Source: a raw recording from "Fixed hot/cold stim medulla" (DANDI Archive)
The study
The authors use two-photon calcium imaging in live larval zebrafish to ask how neurons of the medulla represent hot and cold, while the water flowing past the fish is warmed and cooled.

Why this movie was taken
It is one of many optical planes recorded one after another, each during its own run of a similar temperature sequence; it was not chosen for what it shows. Fish 85, 6 days post fertilisation, nac -/-; Elavl3-H2B:GCaMP6s; plane index 10, aimed at the medulla, though neighbouring regions may be included. The indicator is in neuronal nuclei: each small spot is a nucleus, brighter when its neuron is active. One grey panel, 171 frames, each a 6.3 s average, 0-1068 s; brief events are blurred. Pixels 0.893 µm. Approximate temperatures (°C): 24.6 at start; cools to 18.1 (26-76 s); 25.1 by 101 s; 24.0 by 135 s; 31.0 by 159 s; 28.7 by 194 s; 33.8 by 214 s; drifts to 31.9 by 318 s; cools to 17.8 by 412 s, held to 497 s; 25.1 by 540 s, held to 625 s; 32.9 by 666 s; near 32.3 to 741 s; 25.2 by 806 s; 24.0 by 867 s; 17.7 by 922 s, held to 970 s; 29.3 by 1006 s; 25.1 by 1050 s; 30.5 at end. Smoothed 1.3 px, fixed contrast, no motion or bleaching correction; focus may drift; orientation may be rotated or mirrored.

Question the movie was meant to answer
Does the brightness of nuclei in this plane change with water temperature, and if so where, when and in which direction?

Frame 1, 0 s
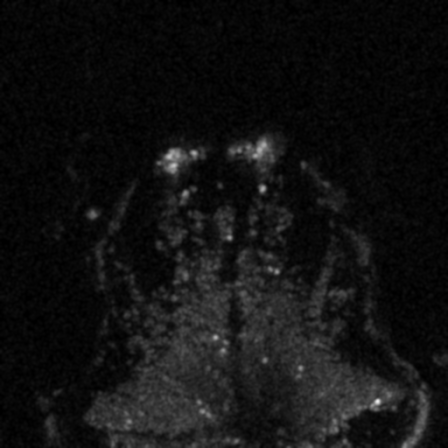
This plane cuts through the hindbrain of a 6-day-old larva, probably mostly medulla, whose two halves of densely packed neurons flank a dark midline that is largely free of nuclei. Each neuron carries GCaMP6s in its nucleus, so sustained firing raises nuclear calcium and brightens that spot, with slow rise and decay. The thin outlines on either side are probably skin or membranes around the brain. The tapering end is caudal: in another plane of this fish the same hindbrain narrows there toward the spinal cord.

In fish, sensory neurons of the trigeminal and dorsal root ganglia detect skin temperature and send axons into the hindbrain. Earlier work found hindbrain neurons that signal heat level or its rate of change, some excited and others suppressed, and brain neurons that combine thermal cues with the fish's own movements [PMC12151342]. The experiment will cool and warm the water repeatedly to see whether neurons here respond, and whether hot and cold recruit different cells.

At about 24.6 °C, before the first cooling, most neurons are dim, consistent with low calcium. A few isolated nuclei shine near the midline and along the broad end, and two paired clusters at the narrow end are brightest. Their bilateral symmetry suggests matching populations on the two sides, but one frame cannot separate ongoing firing from strong indicator expression or closely packed cells.

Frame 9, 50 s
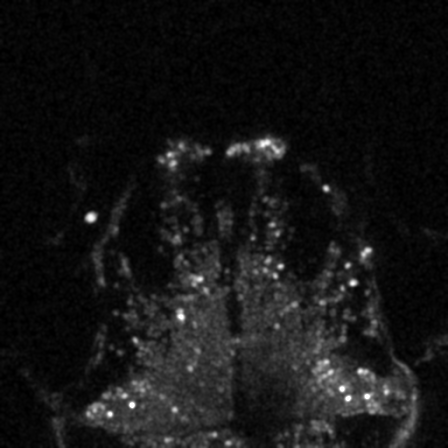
As cooling begins, a selective set of neurons raises its nuclear calcium on both sides of the brain. The lateral corners of the broad end lead: a few sharply bright nuclei appear there by 25 s, intensify by 31 s, and are joined by many neighbours by 50 s, part-way through the fall to 18 °C. More lateral cells and small groups nearer the narrow end follow, while most medial neurons stay dim. Slow spread fits cold-driven input recruiting more neurons as temperature drops, with nuclear calcium accumulating.

Onset sits close to the approximate start of cooling, so arousal, swimming or spontaneous activity remain alternatives until the next cooling. An isolated spot outside the brain outline, possibly a peripheral neuron, was already brightening earlier, which argues against a purely cold response there.

The plane shifted before about 25 s, so the vanished midline spots do not demonstrate silencing. Later brightening occurs in steadier tissue and more probably reflects activity.

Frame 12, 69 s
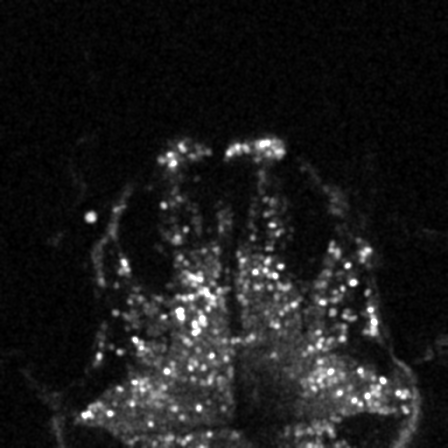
Late in the cooling, the response spreads from the lateral cells into the medial hindbrain. By 57 s a compact group beside the midline on one side and a pair of cells opposite have brightened. The largest step comes between 63 and 69 s, at perhaps 19 °C, when many medial neurons on both sides raise their nuclear calcium together, most densely on one side. Several nuclei in the narrow-end clusters brighten as well, so these clusters join the cold response. The tissue moves by less than 0.3 µm in this step, so focus drift is an unlikely cause.

Such abrupt, shared recruitment during a gradual temperature fall could mean many neurons crossed a cold threshold, but a swim or arousal command engaging premotor networks would look similar.

The cells also differ in timing. The opposite pair is already fading by 69 s, as are some early lateral nuclei, while others stay bright. This probably mixes transient responses, perhaps to the change itself, with sustained ones. The isolated peripheral spot stays bright throughout.

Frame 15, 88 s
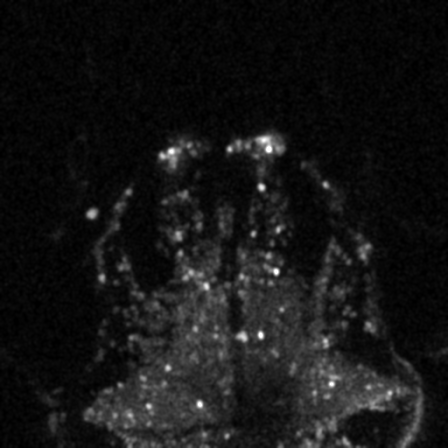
As the water rewarms from about 18 °C, most of the recruited neurons stop or sharply reduce their firing, and their nuclear calcium drains away. Lateral and medial cells on both sides are still largely bright at 75 s, near the coldest point. They begin to dim together by 82 s, and by 88 s, at perhaps 21-22 °C, the cold-driven population has lost more than half its signal. Because nuclear GCaMP6s decays over seconds, firing probably fell near the turn to warming. The match to the temperature reversal supports cold drive, although the end of a swim or arousal episode is not excluded.

A few cells behave differently. Nuclei in a row beside the midline stand out by 82 s and two of them are brightest at 88 s, as is one near a narrow-end cluster, so they may respond to warming or rebound from inhibition. A medial nucleus near the broad end stays bright, arguing for sustained activity or strong expression. Slight changes in the outlines at 88 s suggest a small focus shift, so these single-cell changes are tentative, but the widespread dimming began earlier.

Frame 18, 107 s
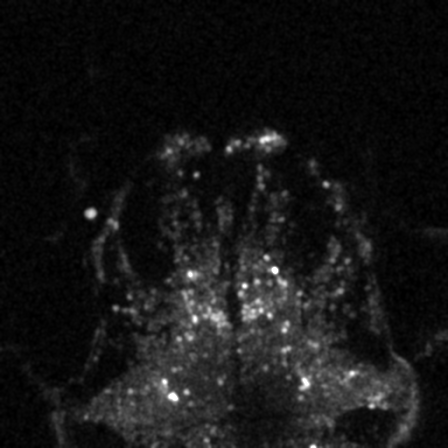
Most hindbrain neurons stay quiet through the late rewarming, then a new group appears as the water returns to about 25 °C. Medial nuclei remain dim at 94 s; at 101 s clusters flanking the midline brighten on both sides, and by 107 s they resolve into many bright nuclei, where a frame or two earlier few were visible. Paired nuclei toward the broad end also stand out.

This could be a response to warming, which is rapid here at nearly 0.3 °C per second, rebound after cold, or motor-related firing. The tissue moves about 2 µm between 88 and 94 s and stays displaced, and the 101 s image is smeared, so the fish probably moved. Some "new" cells may simply have entered focus, and the midline pair lost after 94 s need not have fallen silent. However, medial nuclei were still dim at 94 s, after most of that displacement, so the later brightening is probably largely real firing.

One lateral corner acts separately: a few nuclei brighten by 94 s and more join by 101 s before the group thins. That brief, one-sided activity may be warming-driven, but needs repetition. The peripheral spot dims around 88-94 s and recovers, most simply because the tissue moves there.

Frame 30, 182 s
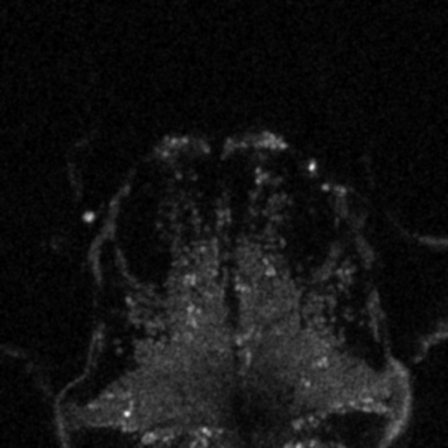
The first strong warming drives a brief burst across the medial hindbrain, then leaves a smaller midline group active. Most of the population seen at 107 s has already faded by 113-119 s, while the water stays near 24-25 °C. A few nuclei in one lateral corner flare around 126-132 s and fade by 144 s; the slight cooling to 24 °C or spontaneous firing could explain them.

At 151 s, as the water passes about 29 °C, dozens of nuclei flanking the midline brighten together on both sides. By 157 s most have dimmed, although the water is still warming toward 31 °C. So short a response fits cells that fire to rapid warming, here about 0.3 °C per second, or to a swim it triggered. The tissue also moves about 3 µm as the burst appears, so some nuclei may have entered focus.

A compact midline cluster toward the broad end lasts longer. It is visible but dim at 119 and 144 s, brightens by 157 s, is joined by more medial nuclei at 163-170 s, and is faint by 182 s, after slight cooling. Lateral cells stay largely quiet. At the peak of this burst about half as many nuclei are active as in the coldest part of the first cooling.

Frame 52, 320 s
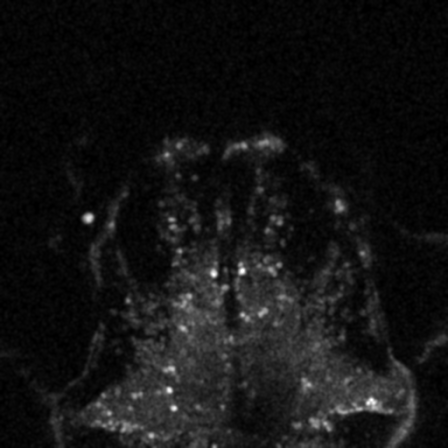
The stronger heating again recruits a broad medial population that mostly fires briefly. At 207 s, as water climbs through about 32-33 °C, many nuclei flanking the midline are bright on both sides, where few were at 201 s. By 226 s fewer stand out, including a row across the midline and a group lateral to it on one side; by 251 s most are dim although the water remains hot. The row stays faintly recognisable, so its dimming probably reflects reduced firing. Rapid warming or a swim it triggered could explain the burst. The tissue moves about 2 µm early on, which blurs cell identities.

Neurons in the lateral corners behave differently: scattered bright nuclei persist there from 251 to 320 s, in tissue that barely moves, and may track sustained heat. Similar corners lit up during cooling, but the cells may differ.

A pair beside the midline, visible by 251 s, is much brighter at 320 s, together with a few neighbours. Cooling has barely begun, so spontaneous or motor-related firing remains possible.

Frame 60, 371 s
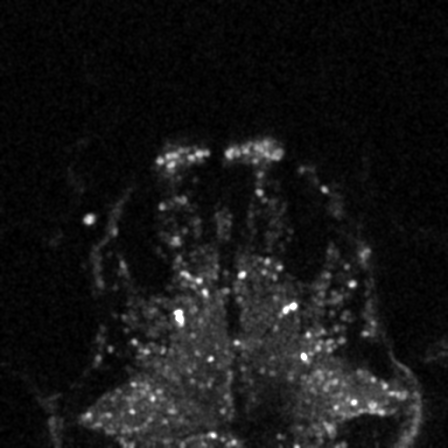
A second wave of cooling recruits hindbrain neurons on both sides, starting while the water is still warm. A few nuclei in one lateral corner and a diagonal row beside the midline brighten from about 339 s. Between 352 and 364 s, compact medial groups on opposite sides become intensely bright and many lateral nuclei join them, remaining bright at 371 s. By interpolation the water is then only about 24-25 °C, near the starting temperature at which most neurons were quiet. These cells may therefore signal falling temperature relative to recent heat rather than absolute cold, although a swim or arousal remains possible.

Meanwhile one member of the earlier midline pair fades by 364 s while its partner stays bright, and a small medial group also fades, perhaps as heat drive is withdrawn.

The narrow-end clusters sharpen and tissue outlines change gradually, so slow focus drift probably contributes. It could bring some cells into view, but the staggered brightening of the diagonal row favours real activity. The peripheral spot again stays bright regardless of temperature.

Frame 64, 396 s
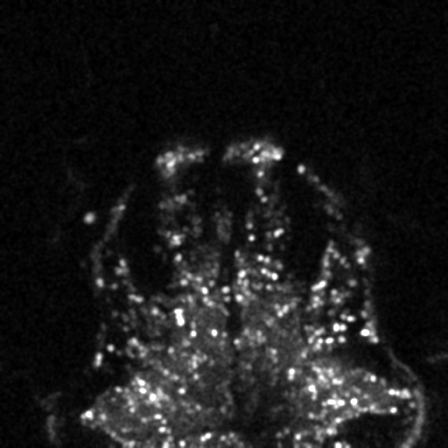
The second cooling now repeats the recruitment order of the first, which strengthens the case for cold drive. From 377 to 390 s, as the water falls from about 23 to 21 °C by interpolation, lateral neurons and the broad-end corners progressively raise their nuclear calcium on both sides, most clearly on one. Then, between 390 and 396 s, many medial neurons brighten together near 20 °C, close to where the first cooling recruited them. A cold threshold, or input accumulated during cooling, could explain this; a swim or arousal triggered by cold would also fit.

Other neurons are already dropping out. One compact medial group fades steadily from 377 to 390 s while its opposite counterpart stays bright, and a bright lateral nucleus and part of the diagonal row also weaken. These cells may respond to the onset of cooling or adapt, whereas the newly active ones favour colder water. Tissue outlines hold fairly steady, so focus drift cannot easily explain rises and falls side by side.

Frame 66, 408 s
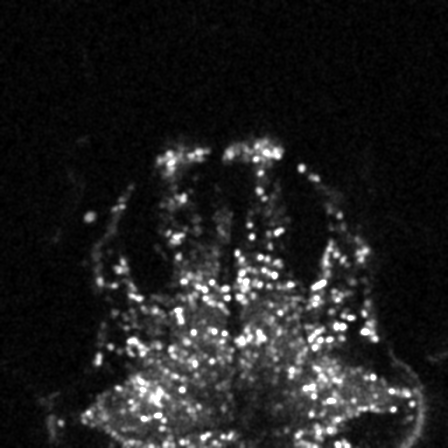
Cold continues to recruit medial hindbrain neurons as the water falls from about 20 to 18 °C, and most cells recruited earlier keep their nuclear calcium high. The clearest newcomers form a compact group beside the midline, midway along the hindbrain: dim at 396 s, several brighten by 402 s and are intense by 408 s. Fewer cells brighten opposite them, so the response is bilateral but uneven. Nearer the narrow end, more nuclei flanking the midline also brighten by 402 s. This build-up fits staggered cold thresholds or calcium accumulating under sustained input, though ongoing swimming or arousal could also contribute.

Recruitment is not universal: a short diagonal group lateral to the midline loses most of its brightness by 408 s, perhaps through adaptation or inhibition. The tissue moves back by about 1 µm between 396 and 402 s, so some nuclei that first appear then may have entered focus. From 402 to 408 s it hardly moves, and the group beside the midline keeps brightening, which favours real firing. A few nuclei along the tissue outlines brighten too; some of them also did so in the first cooling, so they may be cold-active cells.

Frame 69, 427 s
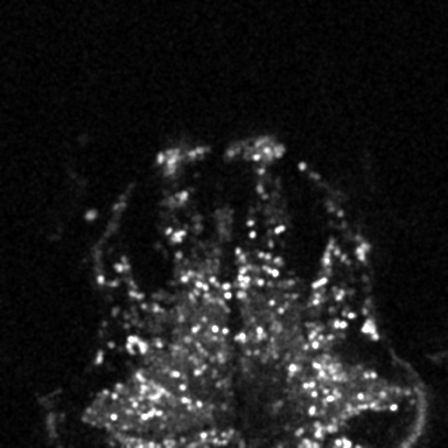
With the water now held near 17.8 °C, part of the cold-recruited population winds down while another part keeps its nuclear calcium high. The compact group beside the midline, so intense at 408 s, loses brightness step by step and is reduced to a few distinct nuclei by 427 s. A small, more lateral group on the opposite side, intense ever since about 358 s, fades almost completely within some 15 s of the temperature levelling off, and many dimmer medial cells also weaken. Since the cold itself persists, these neurons probably adapt or respond to falling temperature, which weakens a simple cold-threshold explanation for them. The end of a cold-triggered swim would look similar.

Rows flanking the midline nearer the narrow end and many lateral nuclei are still bright, so they adapt more slowly, if at all. A nucleus near the inner edge of one broad-end corner even brightens by 421 s. The tissue shifts slightly, so single-cell gains and losses remain tentative, but drift alone poorly explains gradual fading beside steady neighbours.

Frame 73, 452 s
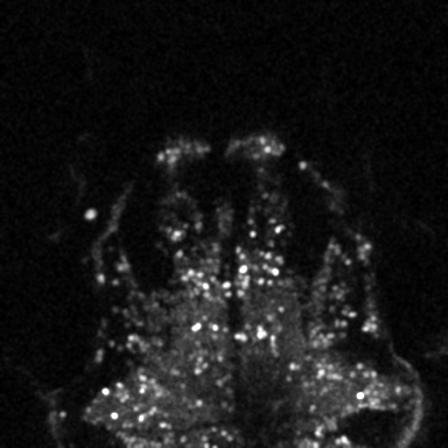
With the water still held near 17.8 °C, the lateral neurons progressively lose nuclear calcium, so much of their cold response is also adapting, only more slowly than the medial group did. A diagonal band of bright nuclei lateral to the midline dims steadily from 427 s and is barely distinguishable by 452 s. Many cells in both broad-end corners weaken over the same period, and the narrow-end clusters lose brightness too.

The rows flanking the midline nearer the narrow end hold up better, making them stronger candidates for reporting cold itself, or a motor state that outlasts its onset. A few neurons rise against the trend: one beside the midline, a small group midway along the hindbrain, and single nuclei in each corner brighten over successive frames. They may be late cold responders, or cells released from inhibition.

The tissue moves by less than half a micrometre, so sideways drift explains little of this decline, though slow focus drift may exaggerate some losses and gains.

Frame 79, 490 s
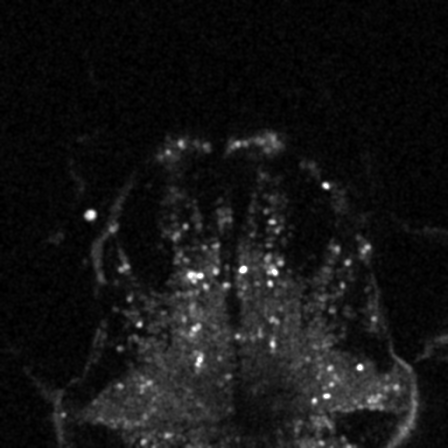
The cold response keeps winding down during the steady hold near 17.8 °C, leaving only a few persistently bright neurons. The number of distinctly bright nuclei falls by more than a third between 459 and 490 s. Lateral cells on both sides and one broad-end corner lose nuclear calcium step by step, and the rows nearer the narrow end thin too. One intense nucleus beside the midline and a few cells opposite remain bright, making them better candidates for reporting cold or a lasting motor state. The small mid-hindbrain group that had been rising fades from about 459 s, so its late response was transient.

Against this decline, the other broad-end corner has a one-sided burst: a few nuclei brighten by 471 s, about ten are intense at 477-484 s, and most have faded by 490 s. Constant temperature argues against a direct response to change; spontaneous or movement-related firing is more likely. A compact medial group also brightens and stays bright.

The tissue is almost motionless throughout, so these losses and the corner burst probably reflect firing rather than drift.

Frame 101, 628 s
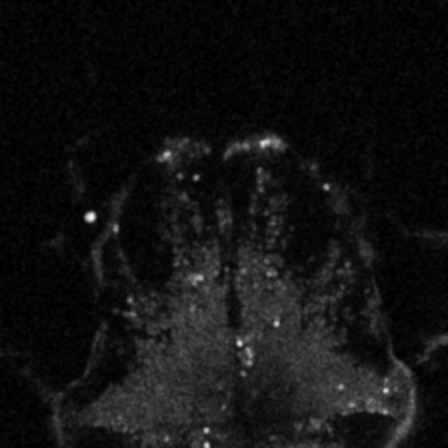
Rewarming shuts down most of what remained of the cold response. By 515 s, part-way up from 17.8 °C, many medial and lateral nuclei have lost calcium. The intense nucleus beside the midline weakens by 515 s and is faint by 534 s, which fits cold signalling, although a motor state ending would look similar. The compact medial group that brightened late in the hold stays intense to about 528 s, and a nucleus on the other side nearer the narrow end to 534 s, so their firing outlasts the deepest cold. No medial burst accompanies this warming, unlike the earlier ones. It is slower, about 0.17 against 0.25-0.3 °C per second, and the tissue moves as far, so those bursts probably depend on rapid warming.

During the hold near 25 °C most neurons stay quiet, as at the start. One medial nucleus strengthens gradually from 559 to 603 s, and two near a narrow-end cluster appear by 584 s; they may be released from cold suppression, though slight refocusing could contribute. Broad-end corner cells keep flickering, including a brief burst on the opposite side at 503-522 s, suggesting some corner activity is spontaneous or movement-related.

At 628 s, as warming begins, a midline cluster brightens. It lies near the earlier warm-recruited group, but the heating ahead must test that link.

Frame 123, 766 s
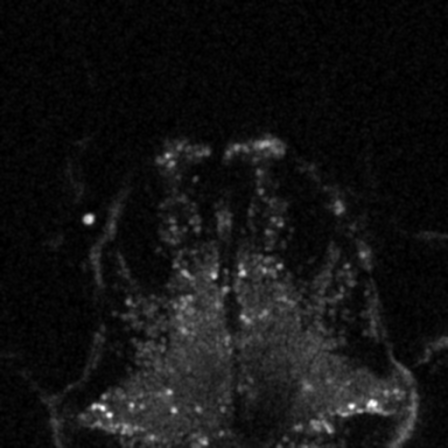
The second strong heating again drives a brief medial burst and slower corner activity, strengthening the case that heat recruits both. A midline cluster lights up first, at 628-635 s, as warming starts. At 641-647 s, as water climbs through about 29-31 °C, about seventy nuclei flanking the midline are bright on both sides, roughly three times as many as at 635 s. By 653 s, near 32 °C, most of these have dimmed and the cluster has faded. The cluster also brightened with the earlier heatings, so it probably reports the onset of warming rather than heat itself.

Scattered nuclei on both sides and a row across the midline last longer. They stay bright to 672 s but are mostly dim by 697 s, although the water is still above 32 °C. The row and one lateral group remain faintly recognisable, so refocusing alone poorly explains the loss; these neurons probably respond to warming or a swim it triggers, then adapt. The tissue moves about 2 µm as the burst appears, which makes cell identities uncertain. Corner neurons gain calcium from 672 to 741 s, consistent with sustained or accumulating heat input.

At 766 s, cooled only to roughly 30 °C, some inner corner cells dim while the opposite corner brightens. Paired medial nuclei also brighten, again favouring a response to falling temperature over absolute cold.

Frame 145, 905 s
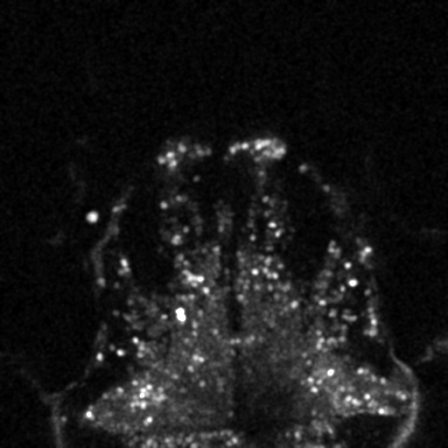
Cold recruits hindbrain neurons for a third time, after a cooling that stays mild leaves most of them quiet. As the water falls from about 30 to 25 °C, the paired medial nuclei fade. One broad-end corner dims after about 798 s, while the other flares on its own until 823 s before going quiet by 836 s. A short row across the midline stands out at 810 s, but most neurons remain dim through 861 s.

When cooling resumes, a compact group beside the midline and a pair opposite, the same positions that led the first two coolings, brighten at 873-880 s, near 22-23 °C, together with a few corner cells. Lateral and corner cells follow by 892 s. By 905 s, near 20 °C, many lateral, medial and corner neurons are active on both sides. Both coolings proceed at about 0.11 °C per second, so the temperature reached must matter, not only the rate of fall. This third recurrence makes chance swimming less likely, though cold-triggered swimming remains possible.

The pair largely fades by 905 s, suggesting a transient onset response, while the compact group stays intense. The tissue moves by less than 0.3 µm as recruitment spreads, so refocusing cannot explain it.

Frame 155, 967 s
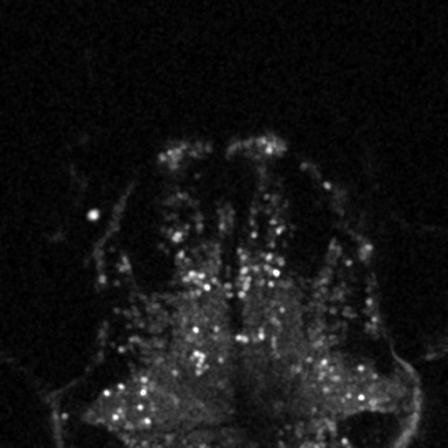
The third cold response peaks as the water reaches about 17.7 °C, then adapts while the cold persists, repeating the second hold. By 917 s many medial, lateral and corner neurons have gained nuclear calcium on both sides, and they stay bright at 924 s. Lateral and many corner cells then dim from 936 to 967 s, whereas groups flanking the midline toward the narrow end stay bright. These medial neurons probably receive more sustained cold drive, though a lasting motor state would look similar.

The compact medial group, intense while the water was falling, loses most of its signal between 924 and 936 s, soon after the temperature levels off, as it did in the second hold. It therefore probably signals cooling rather than cold. Conversely, nuclei in a row across the midline brighten by 917-936 s and persist to 967 s. A similar row was active during heating; if the cells are the same, they are not heat-specific and may signal arousal or movement.

A slight focus shift after 924 s probably exaggerates some losses and sharpens the few remaining corner nuclei, but the medial groups remain recognisable throughout.

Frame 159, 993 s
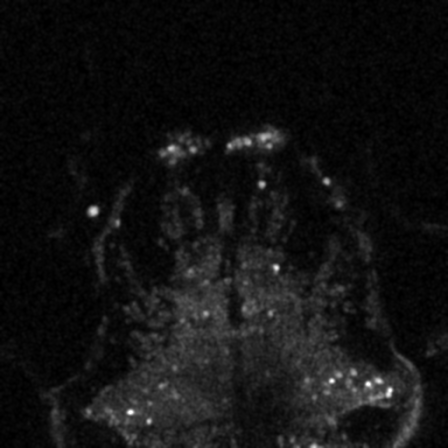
Rewarming shuts down the sustained cold response for a third time, so these medial neurons probably depend on continuing cold drive, although a cold-maintained motor state could end the same way. The groups flanking the midline toward the narrow end are still bright at 974 s, dim together by 980 s, near 20-21 °C by interpolation, and are almost gone by 993 s, near 25 °C. The row across the midline and the compact group near the broad end fade slightly later, consistent with lingering drive or slower calcium clearance. One medial nucleus stays bright throughout, so its activity does not simply follow cold.

As one broad-end corner quiets, the other gains two intense nuclei at 980 s and more lateral ones by 986-993 s, perhaps warming-driven or another spontaneous corner burst. A nucleus near a narrow-end cluster appears by 986 s, as one did during the first rewarming, hinting at warming excitation or release from inhibition. The tissue moves by about 3 µm from 980 to 993 s, but the medial fading began before that.

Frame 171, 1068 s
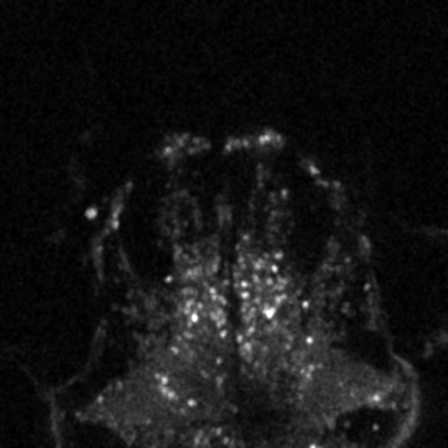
Rapid warming twice ends in a burst of activity in the medial hindbrain. At 999 s, as water warms from about 27 to 29 °C straight after the long cold hold, dozens of nuclei flanking the midline light up on both sides, and most have faded by 1005 s. A midline group lingers, and most neurons stay quiet while the water cools mildly to 25 °C. In the final warming, the midline cluster brightens at 1056-1062 s, and at 1068 s, near 30 °C, dozens of medial nuclei again gain calcium on both sides.

Recent cold therefore does not abolish the response. Both warmings run at 0.3 °C per second or more, so a fast rise seems to be what recruits these neurons. The two bursts differ in pattern: the 999 s burst resembles the one at 107 s, which also followed cold, whereas the last resembles those at 207 and 647 s in hotter water. Starting temperature may select the ensemble. The tissue is displaced by 2-3 µm in both bursts, so some cells may have entered focus, and a swim or startle could drive them; the recording ends before adaptation can be tested.

Overall, this plane responds to temperature in both directions: cooling repeatedly recruits lateral and medial neurons, and fast warming drives brief medial bursts. Without recorded behaviour, sensory and motor contributions remain inseparable.

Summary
In larval zebrafish, skin sensory neurons relay temperature to the hindbrain; nuclear GCaMP6s here reports the firing that follows, smoothed over seconds. Near 24-25 °C most neurons were quiet (0 s, and much of 540-625 s). Each strong cooling (50-75, 339-412, 873-924 s) recruited neurons on both sides. In all three, lateral and broad-end corner cells led, with a compact medial group, and many medial cells joined near 19-20 °C. About half of the nuclei active in any cold episode were active in all three. During the long holds near 17.8 °C many cells faded, so the population adapts; some medial groups lasted longer, then shut down on rewarming (82-88, 515-534, 980-993 s).

Fast warming, at about 0.25 °C per second or more, drove a brief medial burst every time: 107, 151, 207, 641-647, 999 and 1068 s. The slower rewarming of 497-540 s drove none. Corner activity built up more slowly in hot water. Bursts began near 25 °C, so these cells probably respond to the rate of warming more than to heat. Sensory drive, arousal and swimming probably all contribute, since zebrafish have neurons that combine thermal and motor signals [PMC12151342], but behaviour was not recorded.

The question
Yes, with limits. Brightness changes with temperature in this plane. The clearest evidence is cooling: lateral, corner and medial nuclei on both sides brighten in all three episodes (69, 408, 917-924 s, against the quieter 0 and 182 s frames) and largely dim on rewarming (88, 515-534, 993 s). Of 579 nuclei, 95 were at least 1.7 times brighter in every cold period measured than in any neutral one. Nine met that test in both hot holds, because most warming responses are brief. Mild cooling to 24 °C (867 s) left most cells quiet. Suppression by cold was not seen: no nucleus was dimmer by the same margin.

The tissue also moves 2-4 µm during most warmings, at the time of the bursts. Focus alone is an unlikely cause, because a similar movement during slow rewarming brought no burst, and a deeper plane of this fish shows similar brief bursts with almost no sideways movement. Single-cell matches between hot and cold remain unreliable, and the movie cannot separate temperature from movement.

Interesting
1. A compact medial group behaves as a cooling signal. It comes on while the water falls (about 50, 358 and 873 s) and fades within about 25 s of the temperature levelling or reversing, although lateral cells and medial rows toward the narrow end stay active longer. I am fairly sure, since it occurred three times. It stayed quiet in the mild cooling of 741-806 s, so temperature matters too. Cooling ramps of different speeds ending at the same temperature would test it.

2. Medial bursts follow the speed of warming, and their pattern recurs: those after cold resemble each other (107 and 999 s), as do those in hotter water (207, 647, 1068 s). I am moderately sure, because tissue displacement also recurs. Ramps of graded speed with tail tracking and volume imaging would separate rate, movement and focus.

3. The broad-end corners flare on one side without a matching temperature change, as at 477-484 s during steady cold. This could reflect spontaneous or turn-related firing. The burst is certain, in tissue that hardly moved; its cause is not. Tail and eye tracking, plus a constant-temperature control, would help.

